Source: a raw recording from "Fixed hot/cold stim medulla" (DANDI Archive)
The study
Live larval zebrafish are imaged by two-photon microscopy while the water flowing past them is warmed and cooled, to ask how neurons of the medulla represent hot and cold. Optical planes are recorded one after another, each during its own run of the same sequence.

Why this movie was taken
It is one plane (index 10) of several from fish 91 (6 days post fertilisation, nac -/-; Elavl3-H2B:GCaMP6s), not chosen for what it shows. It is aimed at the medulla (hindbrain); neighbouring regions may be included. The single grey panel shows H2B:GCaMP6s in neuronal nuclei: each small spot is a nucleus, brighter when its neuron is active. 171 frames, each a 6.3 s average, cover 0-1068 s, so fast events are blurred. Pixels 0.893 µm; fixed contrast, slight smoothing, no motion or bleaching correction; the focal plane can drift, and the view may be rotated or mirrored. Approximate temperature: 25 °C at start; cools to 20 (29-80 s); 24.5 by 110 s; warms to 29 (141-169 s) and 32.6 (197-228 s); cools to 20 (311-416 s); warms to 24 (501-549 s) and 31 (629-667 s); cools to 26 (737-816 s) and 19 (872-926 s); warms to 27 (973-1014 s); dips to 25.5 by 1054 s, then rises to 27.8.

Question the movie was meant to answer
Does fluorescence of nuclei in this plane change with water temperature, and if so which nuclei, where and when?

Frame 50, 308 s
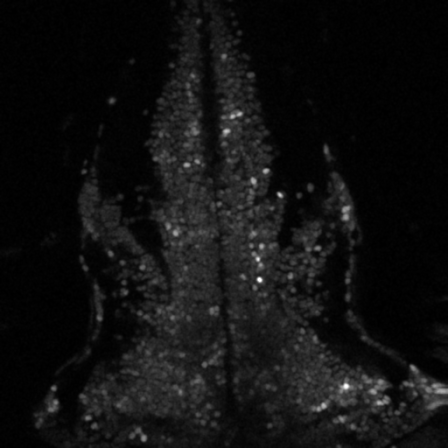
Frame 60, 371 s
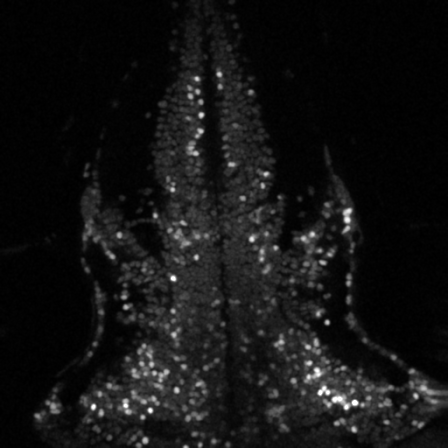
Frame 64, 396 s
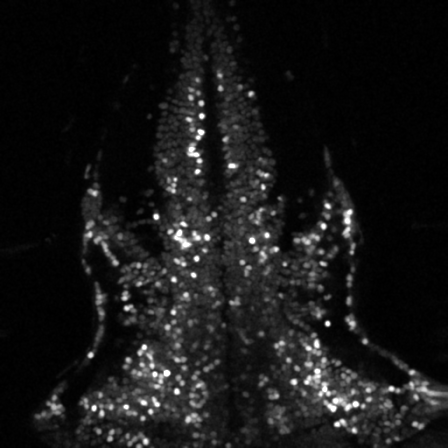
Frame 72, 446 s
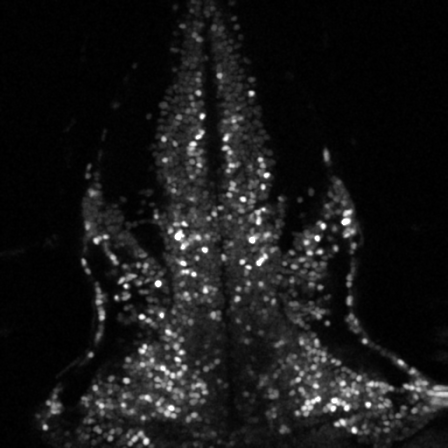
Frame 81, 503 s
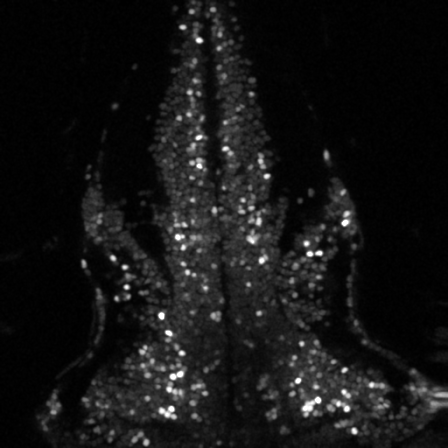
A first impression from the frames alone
The same few one-sided neurons switch on in both long hot holds, slowly. Seen: two very bright nuclei with the same spacing and place are present at 302-308 s and again at 697-729 s. They are dim at 333 s and by 760 s, and no equally bright partner appears across the midline. In the first hold they are weaker at 270 s than at 302 s, although the water was already hot, so they build up. Inference: they may be heat-accumulating neurons, perhaps integrating over tens of seconds. Most other nuclei are dim at these times, which makes general gain unlikely.

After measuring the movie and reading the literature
One warm-active hindbrain cell, no heat accumulator shown
In one young zebrafish, one hindbrain neuron brightened in both long warm periods of a recording, but its slow build-up occurred in only one of the two, its companion was not specific to heat, and the warm response did not return in both periods of a repeat run in the neighbouring plane.

Two parts of the proposal fail or are unproven. The slow build-up appears in 1 of 2 warm holds, and the both-holds response did not recur in the 1 other run that could be depth-matched. The cause is untested: there is no tail record, and no second fish could be examined.

What stands is narrower. Nuclei A and B return at the same positions in both holds. Because heating shifts the focal plane, I compared only frames whose surrounding, mostly inactive nuclei match the other hold. B exceeds 0.4 in 4 of 8 matched frames of the first hold and 7 of 7 of the second, against 0 of 23 below 27 C and 2 of 18 in other warm frames, both just as cooling began. Only B, of 78 bright nuclei, passes this criterion. That is selection after the fact, but it rules out a general gain change and makes focus an unlikely cause. B is not exclusively hot: it reached 0.39 at 100 s (22.9 C) and, at poorer depth match, 0.46 at 19 C. A exceeds 0.4 in 5 of 7 matched cold frames, so it is not shown to be a heat cell; an overlapping nucleus complicates its identity.

In the first hold B climbs by 0.74 units per minute at matched depth, a point in favour of accumulation. In the second it is flat (-0.06 per minute), already near the display ceiling at the first matched frame; the earlier part of that hold is out of depth, so a prior rise cannot be excluded. In plane 9, B's place exceeds 0.4 in 2 of 3 early first-hold frames and 0 of 6 second-hold frames. Planes 7 and 14 do not match in depth.

One-sidedness is unsettled. No equal left nucleus shows at the quoted times, but three left nuclei in roughly mirror places flashed once at 257 s and were also active at 88-100 s and in cold. At left-matched depth they exceed 0.4 in 1 of 4 and 0 of 6 frames of the two holds.

Could processing make this? Averaging 15 frames mixes depths during motion, can fuse neighbouring nuclei (likely for A) and hides fast events; clipping hides further growth in hold 2. Neither would produce B's matched-depth difference, though small residual depth errors remain.

The closest opened work shows temperature-dependent lateralised hindbrain activity and one-hemisphere turning circuits, neither following a single cell through warm ramps. The record reports no results. The conclusion is one cell with warm-associated, variable activity in one fish; chance coincidence with state-driven episodes remains possible.

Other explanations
(1) Spontaneous or movement/state episodes coinciding with both holds: for, plane 9 hold 2 dim (0/6), activity at 100 s; against, 0/23 matched frames below 27 C and 0/162 shifts (post hoc). About 20%. (2) Accumulator over tens of seconds: for, +0.74/min in hold 1 at matched depth; against, flat hold 2, plane 9. Early hold 2 is out of depth, so an earlier build-up then saturation is not excluded; B in hold 2 also nears the display ceiling. About 10%. (3) Focus alone: against, matched-depth counts; residual sub-plane shifts remain. About 5%. It does distort A, onset in hold 2 and left-right comparison. (4) Lateralised turning circuit: one left burst at 257 s; but the right was bright too, no atlas position, no tail record. Not testable; possible as the cause under the first explanation or (1). (5) General gain: against, 1 of 78 nuclei passes.

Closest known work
Nearest opened: PMC10171858 (passages), ARTR hindbrain activity at 18-33 C; warming speeds left/right switching (0.1 to 0.6 per s). Same: temperature-modulated lateralised hindbrain activity. Differs: fixed temperatures, population oscillator, no single cell followed through warm ramps. PMC4841782 (passages): ARTR one-hemisphere activity tied to turning, no heat. Abstract only: PMC8456632 (swim statistics versus temperature), PMC12803470 (ARTR states). From memory, searched for and not found: Haesemeyer and colleagues' reports of heat-responsive hindbrain cells; a lead only. Left as new: nothing general, only one cell's variable response in one fish.

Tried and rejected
Whole-field registration (too coarse). Mirror search on right-matched frames (biased), replaced by left-patch matching. Correlates of B: about 48 spots at r>=0.6, mostly right but frames chosen by right-side depth, so not used. My first draft counted plane 14 as a partial repeat and placed plane 9 frames 6 s late; both corrected after a check. Fish 73 map rejected (correlation 0.3). Raw frames, tail movement and atlas position unavailable. The label 'known kind' rests partly on memory, since no opened paper reports such a heat cell.

